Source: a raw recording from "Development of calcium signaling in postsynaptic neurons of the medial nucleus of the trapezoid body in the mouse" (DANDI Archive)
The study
The MNTB is an auditory brainstem relay of glycinergic neurons, each driven by a giant glutamatergic synapse, the calyx of Held. The authors imaged calcium in slices from mice aged one day to three weeks, spanning hearing onset at about day 12, while giving receptor agonists or trains of electrical stimuli.

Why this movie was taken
It is one of many recordings made to compare calcium signalling through different receptors across ages. Here AMPA, an agonist of AMPA-type glutamate receptors, was applied to a slice from a male mouse at postnatal day 14. Widefield GCaMP fluorescence brightens as calcium rises. Left: fluorescence at fixed contrast, not bleaching-corrected. Right: smoothed dF/F against the first 40 s, roughly bleaching-corrected using the last 40 s, without background subtraction; black is -7.9%, dark grey no change, white +23.7%. Paired light and dark edges there suggest tissue movement, slowly darkening cells may be bleaching, and horizontal bands or uniform shifts may be optical. Motion was not corrected. Clip 0 to 595.1 s, 100 frames about 6 s apart (every second raw frame), pixels binned 4x4. Drug times and dose, and the spatial scale, are not recorded; the view may be rotated or mirrored.

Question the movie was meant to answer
Does calcium in MNTB neurons at this age change when AMPA is applied and, if so, in which cells, when and how?

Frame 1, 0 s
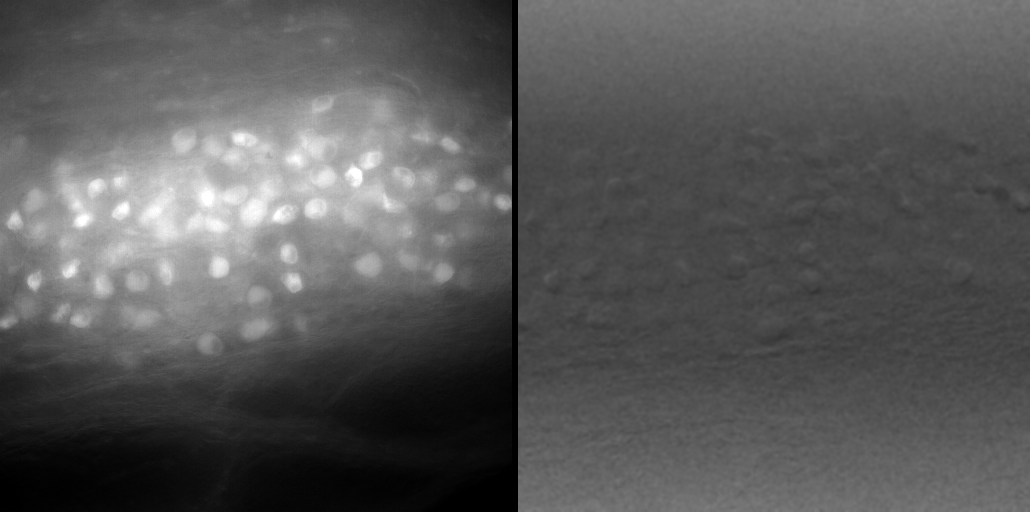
The medial nucleus of the trapezoid body relays timing information in the sound-localisation circuit. Its principal neurons, probably most of the compact, rounded somata in this band, have little dendritic complexity. Each normally receives one calyx of Held, whose glutamate opens fast AMPA receptors and drives a spike almost one for one; the neuron then releases glycine onto other auditory nuclei. The fine fibres running along the band and beside it are probably trapezoid body axons, but the calyces themselves cannot be identified here.

Bath AMPA bypasses the calyx and acts on the receptors directly. Calcium could enter through AMPA receptors lacking GluA2, or through voltage-gated channels opened by the depolarisation, while pumps, exchangers, buffers and mitochondria limit the rise. At P14, two days after hearing onset, the question is how much of that response remains.

For now the neurons appear to be at rest: dF/F is close to baseline across the nucleus, with only faint light-and-dark cell outlines that fit slight tissue movement. The somata differ in raw brightness, and some have a dimmer centre, consistent with GCaMP kept out of the nucleus. That reflects expression and focal depth as well as calcium, so bright cells are not necessarily active ones.

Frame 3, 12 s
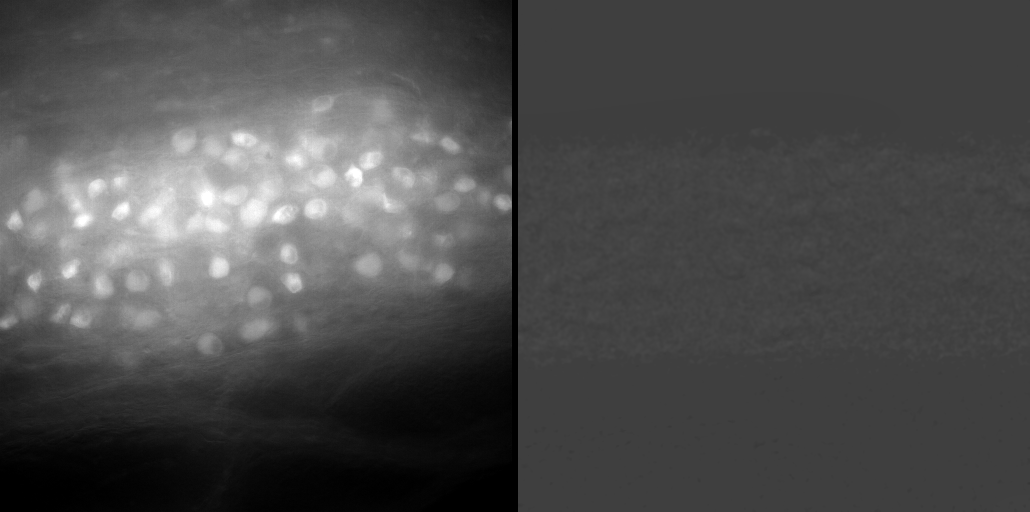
The MNTB neurons remain quiet: no soma gains or loses calcium signal on its own over these 12 s, and the raw brightness of individual cells holds steady. The faint paired edges around cells fade as dF/F flattens, which fits the tissue settling toward its average baseline position. The lighter regions on both sides of the nucleus fade too, but they are broad bands that ignore cell borders, so they are probably optical rather than calcium leaving the axons.

This quiet is plausible for a slice, where the calyces have lost their drive from the cochlea. In other work, low-threshold Kv1 potassium channels also hold MNTB neurons near rest and limit repetitive firing. Occasional single spikes could still go unseen at about 6 s between frames, and a steady calcium level would be absorbed into the baseline. There is no sign yet of a response to AMPA.

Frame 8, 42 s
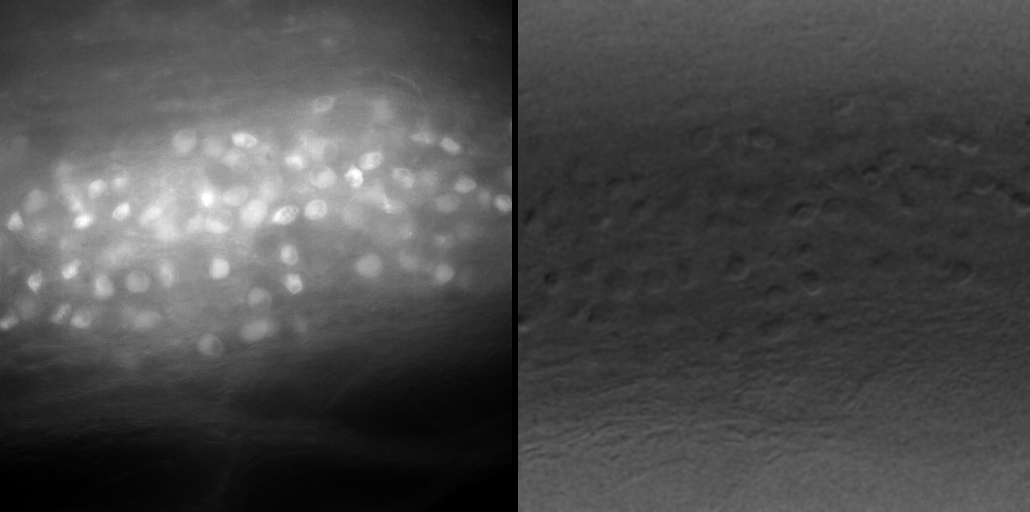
The MNTB neurons still show no calcium response: no soma brightens as a whole through 42 s. Raw brightness has instead slipped by about 5% since the start, in every cell and the tissue between them together, as early bleaching would do. The slice itself is moving, slowly and steadily since the recording began. From about 30 s the somata gain paired edges, mostly dark on one side and light on the opposite side, and these sharpen to 42 s. The fibre tracts beside the nucleus ripple in the same way. A shift shared by cells and axons points to slow drift past the average baseline position, whereas calcium entry should fill individual somata.

A few somata look slightly darker overall, as does the nucleus at 42 s. Bleaching, a small focus change or uneven light could explain this, so it is weak evidence for falling calcium. The flanking tissue brightens at 24 s, recovers by 30 s and brightens again at 42 s, again ignoring cell borders, which supports an optical origin.

Either AMPA has not yet reached the cells, or it has not raised calcium detectably. The drift could come from perfusion, but nothing here establishes that.

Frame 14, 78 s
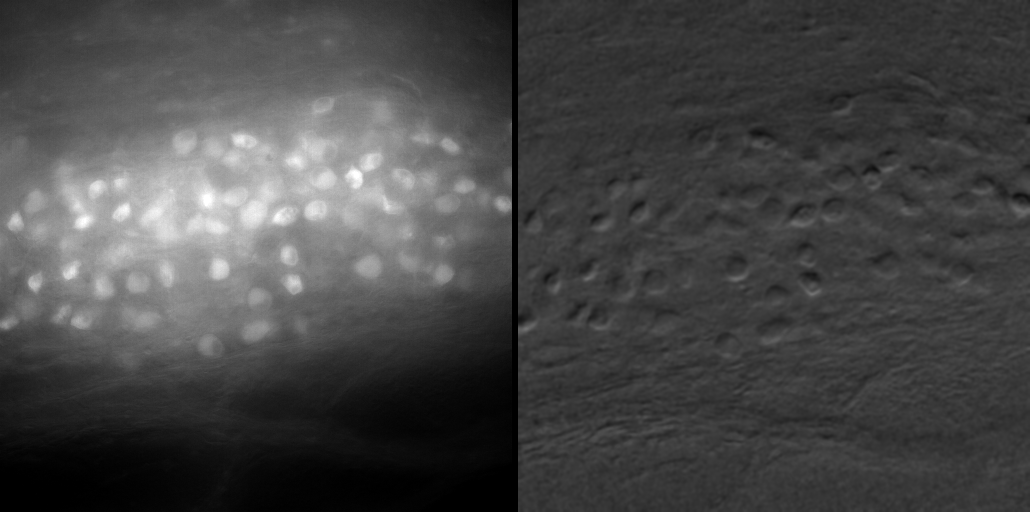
The MNTB neurons still keep their calcium near baseline, with no soma filling with signal as AMPA entry or depolarisation would predict. The paired edges sharpen gradually through 78 s, in the same direction on most somata and on the fibres beside them, so the slice is still drifting. Two or three cells at one margin of the nucleus look slightly lighter around 54 s and fade by 60 s. That is too brief and too close to moving edges to count as a response.

The flanking tissue returns to the level of the nucleus by about 54 s, so the darkening of the nucleus noted at 42 s was probably uneven light rather than falling calcium.

AMPA may not have arrived. If it has, desensitisation could help explain the silence: in other work, MNTB AMPA receptors are rich in fast-desensitising GluA4, and a slow bath rise would desensitise many receptors before a large current developed.

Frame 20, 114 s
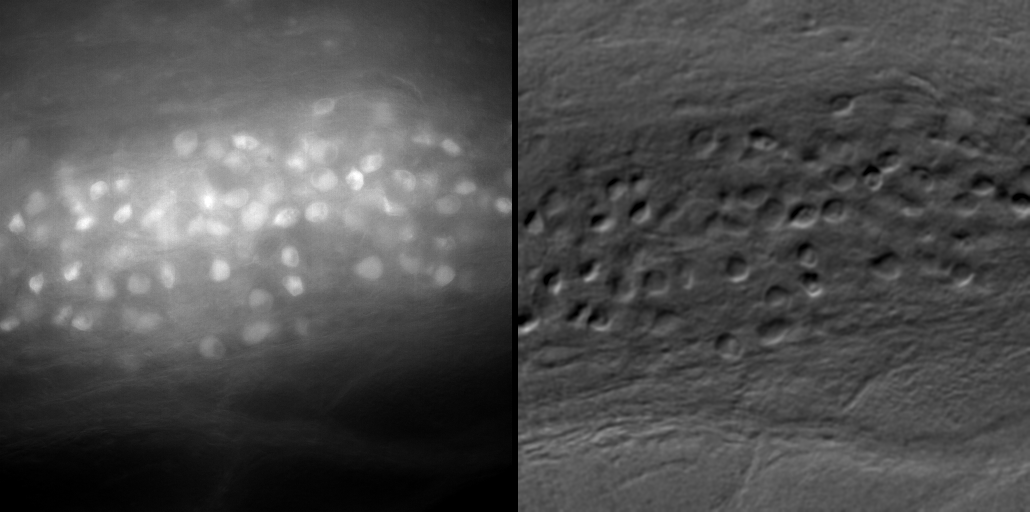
The MNTB neurons still show no clear calcium rise, while the slice shifts more abruptly. Drift is slow through 108 s, then by 114 s nearly every soma sharpens into a dark edge on one side and a light edge on the other, all in the same direction, and the fibre tracts move with them. In the raw signal the cells are slightly displaced rather than brighter. A change in perfusion, perhaps drug arriving, could cause such a step, but so could ordinary mechanical settling.

The tissue flanking the nucleus brightens at 90 s and stays raised. It does so on both sides at once, across axons and the cell-poor region alike, while the band through the middle of the nucleus stays level. Axons and neuropil on opposite sides have no reason to gain calcium together and leave out the neurons between them, so uneven illumination is the likely cause. One blurred, soma-sized patch at the nucleus margin lightens by 108 to 114 s; with the slice moving, it is only a candidate for calcium entry.

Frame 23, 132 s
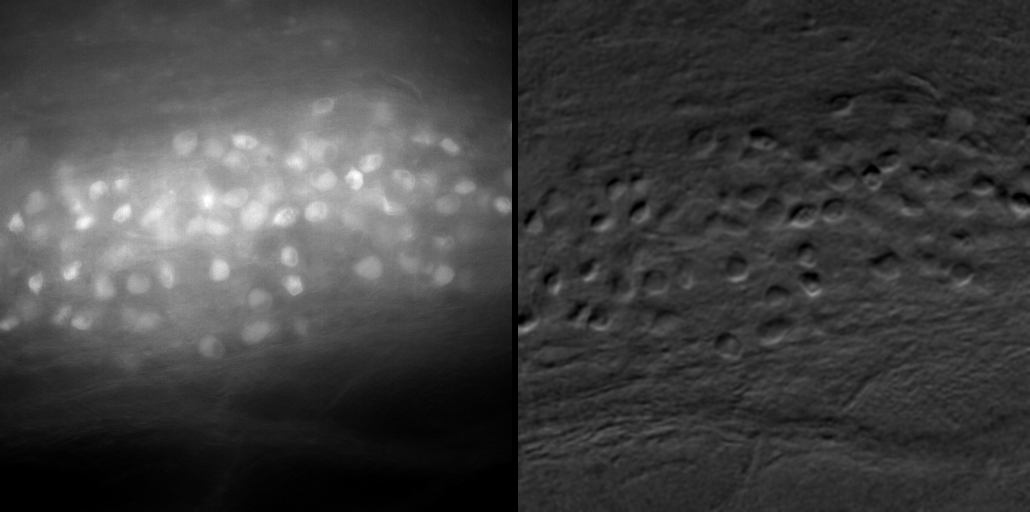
The principal neurons as a group still show no calcium rise through 132 s. The soma edges and fibre ripples weaken together at 120 s, then return by 126 s in the same direction, so the slice slips back towards its baseline position and out again. The 114 s shift was therefore not a lasting one-way step, which makes it poor evidence for drug arrival.

The flanking tissue dims at 120 s, brightens at 126 s and falls below baseline at 132 s, across axons and cell-poor tissue alike, while the middle of the nucleus does not follow. That largely removes the case for a sustained neuropil signal and points to fluctuating, uneven illumination.

The soma-sized patch at the nucleus margin is the exception: it stays slightly lighter than its surroundings throughout, even when the movement edges relax at 120 s. This strengthens it as a possible slow calcium rise in one out-of-focus cell, but a focus change could do the same. If AMPA is present, most neurons are not visibly accumulating calcium.

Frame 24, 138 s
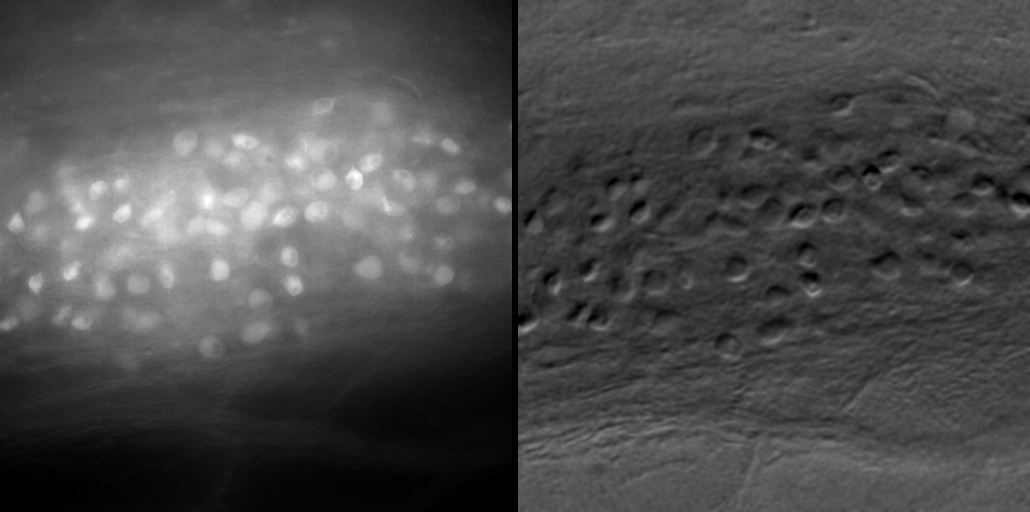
The MNTB neurons did not respond over these 6 s: each soma keeps the same edge pattern and raw brightness, so calcium neither rose nor fell detectably and the slice barely moved. The soma-sized patch at the nucleus margin stays slightly light without growing, so it remains only a candidate for calcium entry.

What changed is the flanking tissue, which jumps from below baseline to clearly above it on both sides while the somata stay still, so movement is not the cause. AMPA could raise calcium in surrounding neuropil, glia or other neurons as well as in the nucleus, but it would be unlikely to do so on both sides within one frame, and by similar fractions in bright and dim tissue, while leaving the middle of the nucleus unchanged. Uneven illumination returning to its earlier level explains this better. Any AMPA present by now is still not producing a visible population-wide calcium load.

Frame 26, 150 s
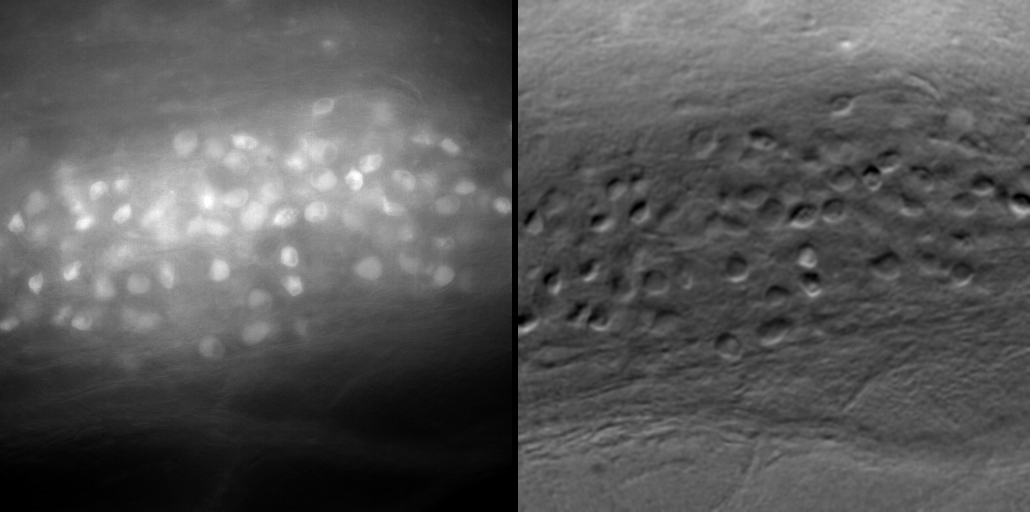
The tissue now begins a shared calcium rise, and one principal neuron rises far above it. From 144 s GCaMP brightens first and most in the tissue flanking one side of the nucleus, reaching about 8% above its 138 s level by 150 s. The rise spreads into the nucleus with decreasing strength, about 2% by 150 s, and is almost absent in the opposite flank. This gradient, and the steady climb through the middle of the nucleus, differ from the earlier two-sided flicker. An even increase in lamp light or a sideways shift would not produce it.

A soma deep in the nucleus, one of a close pair, fills with signal while its partner follows only the weak shared rise. A small spot in the brighter flank rises more strongly too.

Somata and the tissue between them brighten equally, so the shared part could come from dendrites, glia or out-of-focus neurons as much as from the somata in focus. AMPA arriving from one side is the likeliest cause: companion AMPA recordings from other mice also begin to brighten at about 145 to 160 s. Calcium could enter through GluA2-poor receptors, which dominate at this synapse (PMC6961283), and through voltage-gated channels opened by depolarisation.

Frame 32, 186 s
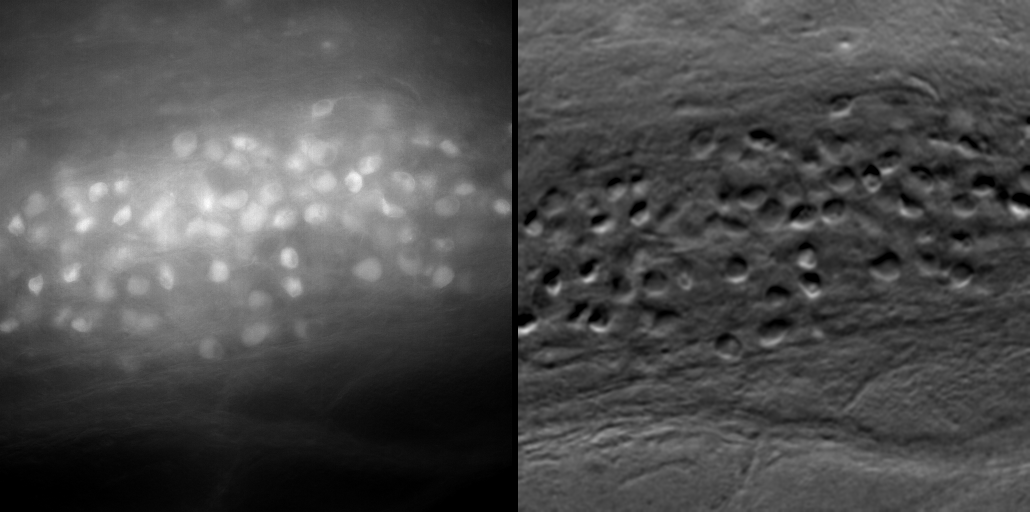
The shared calcium rise peaks and clears, while the strongly responding neuron lets go of its calcium more slowly. Fluorescence in the flank is already falling after 150 s, whereas the nucleus climbs until 156 to 162 s. After allowing for bleaching, every soma sampled is then brighter, by about 4% on average, but hardly differs from the tissue around it. The nucleus returns to its 138 s level by about 180 s. The later peak farther from the flank fits a drug front or excitation spreading across the slice.

The neuron in the close pair peaks about 10% above its expected level. By 186 s some 70% of its excess over the surroundings remains, although drift has restored a dark edge to one side. A few other somata, mostly blurred, rise slightly above their surroundings.

Extrusion and buffering outpacing entry would end the shared rise. Desensitisation could cut the entry, since AMPA receptors here are rich in fast GluA4, but a short drug exposure would do the same. The slice also drifts about twice as fast as before during this interval, perhaps from perfusion or slight swelling. Drift cannot account for the rise, which is over while the displacement keeps growing.

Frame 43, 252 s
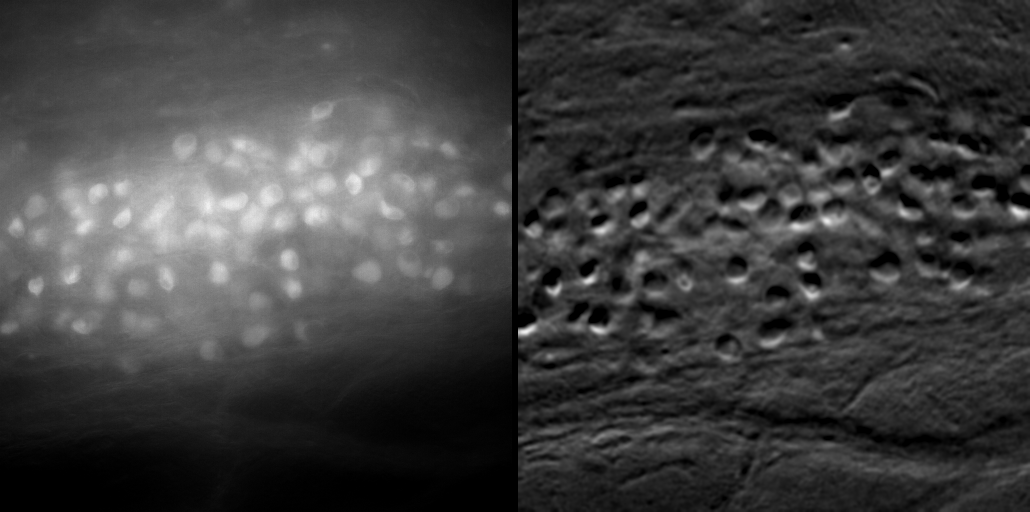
The shared calcium rise is over, but a second principal neuron now shows a transient of its own. A soma in the densely packed middle of the nucleus brightens from about 204 s, reaches roughly 9% above other somata by 228 s, and is already slipping back by 252 s. It was in view from the start, and its neighbours do not brighten with it, so a calcium rise is likelier than a focus change. A burst of spikes opening voltage-gated channels could produce it, late after the shared rise, but it could also be spontaneous.

Other central somata and the blurred tissue between them lighten too, most of them gradually. One of these gains a clearer outline and nucleus as it brightens, so it is probably coming into focus. Dark and light edges strengthen on most cells because the slice keeps drifting, with a brief extra jump at 240 s. These slower changes are weak evidence for calcium.

The first responder continues to lose its excess signal and keeps about a third of it by 252 s. The flanks darken sharply at 252 s while the middle of the nucleus does not, as with the earlier uneven light.

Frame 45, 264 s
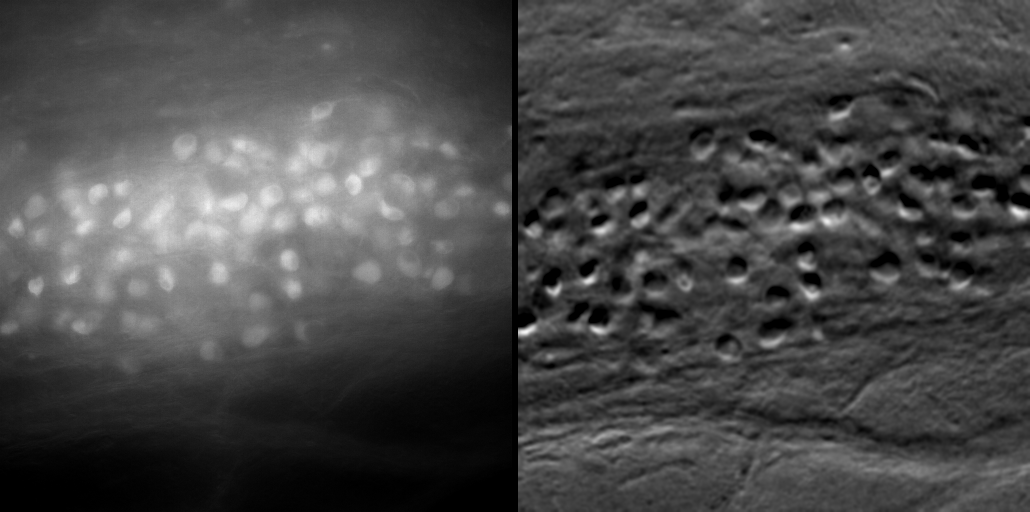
No MNTB soma starts a new calcium rise over these 12 s. The neuron that brightened from about 204 s keeps fading slightly relative to other somata, as removal of calcium by pumps and exchangers would do. The other lighter somata and the blurred tissue between them hold their level. The slice has not stopped: it keeps creeping at about the same pace, too little over 12 s to change the edge patterns visibly. An apparently steady picture therefore cannot separate maintained calcium from a changed focal plane.

One small cell lower in the nucleus keeps a light rim all the way round a darker centre, which simple sideways drift would not give. Raised calcium in cytoplasm around a GCaMP-poor nucleus could, but so could the cell coming into focus.

Both flanks brighten again while the somata stay still, supporting uneven illumination as the cause of their dip at 252 s.

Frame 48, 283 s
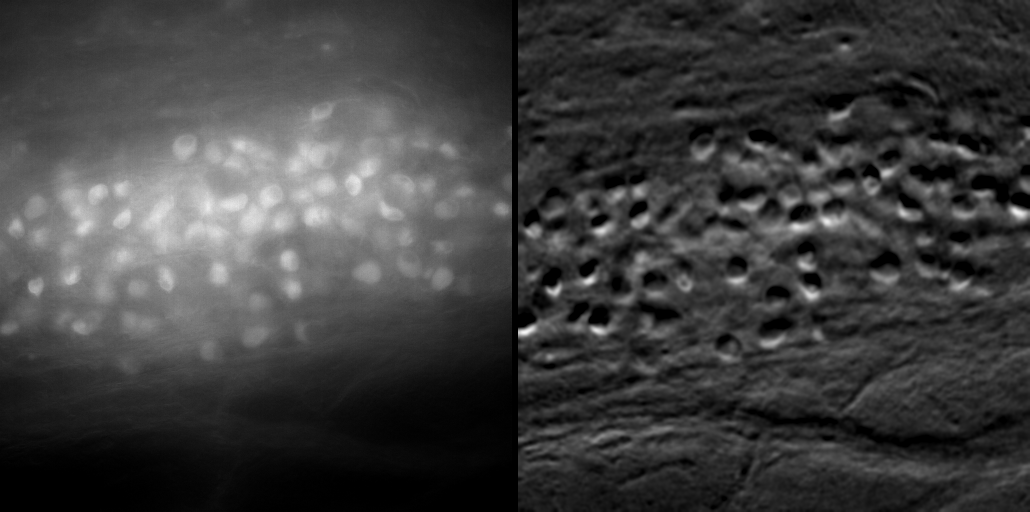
The MNTB neurons show no new calcium rise over these 19 s. The neuron that brightened from about 204 s goes on fading towards its neighbours, so its calcium is probably clearing. The other lighter central somata stay at about the same level, and the small cell keeps its light rim around a darker centre. Slow continuing drift could sustain those appearances by changing focus, so they do not show that calcium entry is continuing.

Both flanks darken, mainly by 283 s, while the nucleus barely changes. The drop takes similar fractions from both sides and spares the middle of the nucleus, as in every earlier dip. That fits uneven illumination better than calcium leaving axons or neuropil on both sides at once.

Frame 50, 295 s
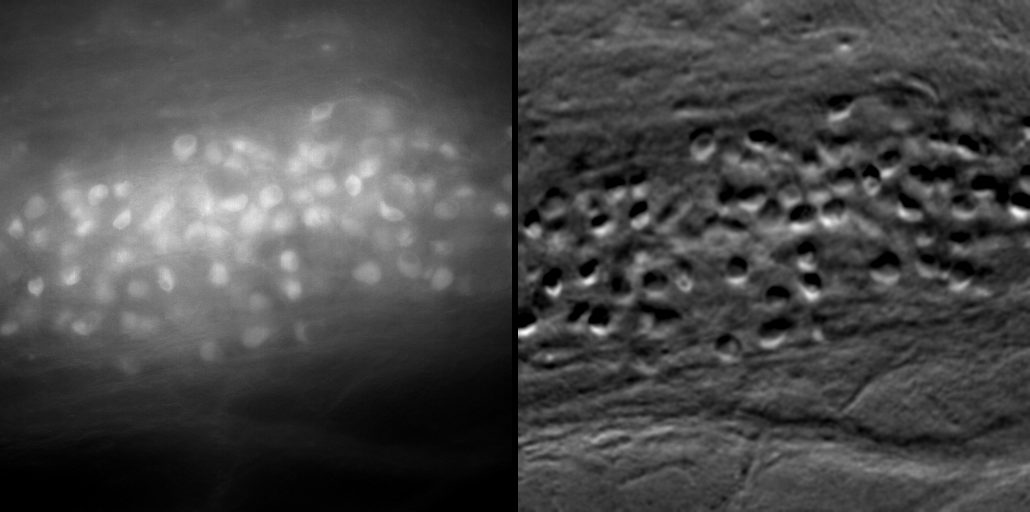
The MNTB neurons change very little over these 12 s. Fluorescence in the nucleus edges up by well under 1%, without any soma clearly filling, and the small cell keeps its light rim. The slice continues its slow drift, so the lighter central somata cannot be read as maintained calcium from their steadiness alone. The neuron that brightened from about 204 s keeps about half of its peak excess over other somata.

The flanking tissue on both sides recovers in steps through 289 and 295 s, undoing the dip at 283 s and again crossing axons and cell-poor tissue together, which fits returning illumination better than calcium entry.

The brief shared rise near 160 s has not yet been followed by a second. If some AMPA remains, desensitised receptors may pass too little current to raise calcium detectably, and buffers would compete with GCaMP for what enters. In other work, calcium-binding proteins in this region vary between species, so the buffering in these cells is uncertain. The drug may equally have washed away.

